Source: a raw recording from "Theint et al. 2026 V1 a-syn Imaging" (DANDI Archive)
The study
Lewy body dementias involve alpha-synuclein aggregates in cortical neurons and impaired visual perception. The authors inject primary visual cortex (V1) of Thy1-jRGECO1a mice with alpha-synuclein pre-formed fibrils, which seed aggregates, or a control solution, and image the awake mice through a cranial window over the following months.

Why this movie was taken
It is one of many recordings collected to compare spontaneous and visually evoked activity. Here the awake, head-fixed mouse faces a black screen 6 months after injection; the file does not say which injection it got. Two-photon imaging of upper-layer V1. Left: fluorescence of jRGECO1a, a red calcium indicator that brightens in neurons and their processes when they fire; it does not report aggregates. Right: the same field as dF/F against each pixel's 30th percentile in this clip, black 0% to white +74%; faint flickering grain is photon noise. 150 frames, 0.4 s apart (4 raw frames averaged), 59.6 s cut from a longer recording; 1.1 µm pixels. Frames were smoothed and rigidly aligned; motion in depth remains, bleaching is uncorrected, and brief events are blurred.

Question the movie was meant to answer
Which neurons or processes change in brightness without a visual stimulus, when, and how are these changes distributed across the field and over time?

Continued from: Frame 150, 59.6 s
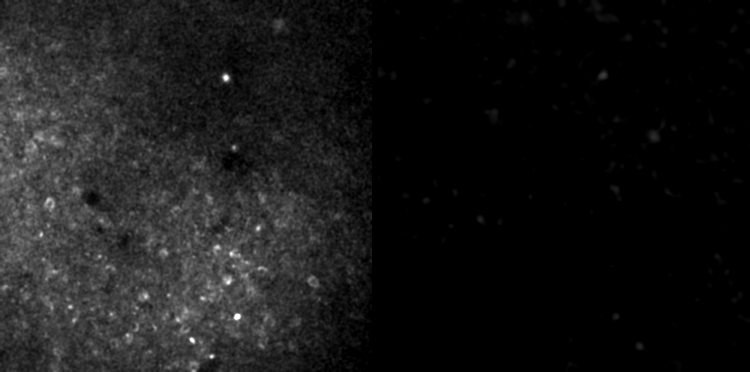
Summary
Excitatory neurons in upper-layer V1 stay active in front of a black screen, presumably through recurrent, thalamic and arousal-related drive. Spikes admit calcium, which brightens jRGECO1a; in these mice the signal halves in about 110–180 ms once a response ends [PMC6181368], so one-frame responses are expected. Firing was sparse and brief: about ten somata at 0.0 s, then small, changing groups, with larger episodes near 9–10, 12–17, 25, 37–38, 43–46, 50–51 and 56–58 s, separated by quiet (21.6, 27.2, 52.4 s). Neurons within an episode usually peaked at different moments, as if sharing raised drive but spiking separately. One soma left of the left vessel recurred (9–10, 12.4, 20.0, 33.6 s), jumped to saturation at 37.2 s, stayed strong through 39.2 s and returned near 43–45, 51, 55 and 57.6 s. A central pair led at 12.8–14.4, 16.8 and 40.0 s. A neuron between the vessels fired at 9.2, 10.8, 22, 38, 50.4 and 56.8 s. Neuropil sometimes rose diffusely with little somatic firing (34.4, 48.4, 54.0 s). The clip ended almost silent.

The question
The movie answers this partly. Scattered somata changed most, usually for one to a few frames, and several recurred. Over half of the strong spots lay in the lower-left quadrant and only about 2% in the quadrant holding the dim area, though weak labelling or an overlying vessel could hide activity there. The left-vessel cell is the best-supported case; its slow declines (37.2–40.4, 58.0–59.2 s) outlast the indicator and suggest continued spiking. Neuropil swung between about 8% below and 12% above baseline, often within 0.4 s. Most of these swings are probably real input changes: resting rings and spots kept their pattern through the lows at 27.2, 52.4 and 59.6 s, and other recordings show similar swings. Small tissue shifts did occur around 36–40, 49.6–51.6 and 56.4–57.6 s, so changes there are less secure. Possible dendritic streaks (37.2, 50.4 s) are unproven. Spike counts, causes of co-activity and any injection effect cannot be read from this clip.

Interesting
1. The left-vessel neuron fired in about ten bouts, sometimes with a weaker neighbour. It could be intrinsically excitable, receive strong local input, or be becoming hyperexcitable. Recurrence is fairly certain; the cause is not. Longer recordings over days, targeted electrophysiology and post hoc phospho-synuclein staining of the same cell would test this.

2. Neuropil rose at 34.4, 48.4 and 54.0 s with little somatic firing, although over the whole clip it tended to rise with the number of active somata. Long-range axons or subthreshold-driven dendrites could carry this signal, perhaps with arousal. Confidence is moderate, because fine structure stayed in place. Axon-targeted indicators, pupil and running records, and a calcium-insensitive reference fluorophore with volumetric imaging would separate input from any remaining movement.

3. Compact bright spots, including one in the dim area, persisted for the whole minute with little dF/F. They may be lysosomal indicator, which is known for jRGECO1a and reported in Thy1 lines [PMC4846379, PMC6181368], autofluorescent material or strongly labelled, inactive cells. Persistence is certain; identity is not. Spectral imaging, LAMP1 staining and uninjected controls would distinguish these.

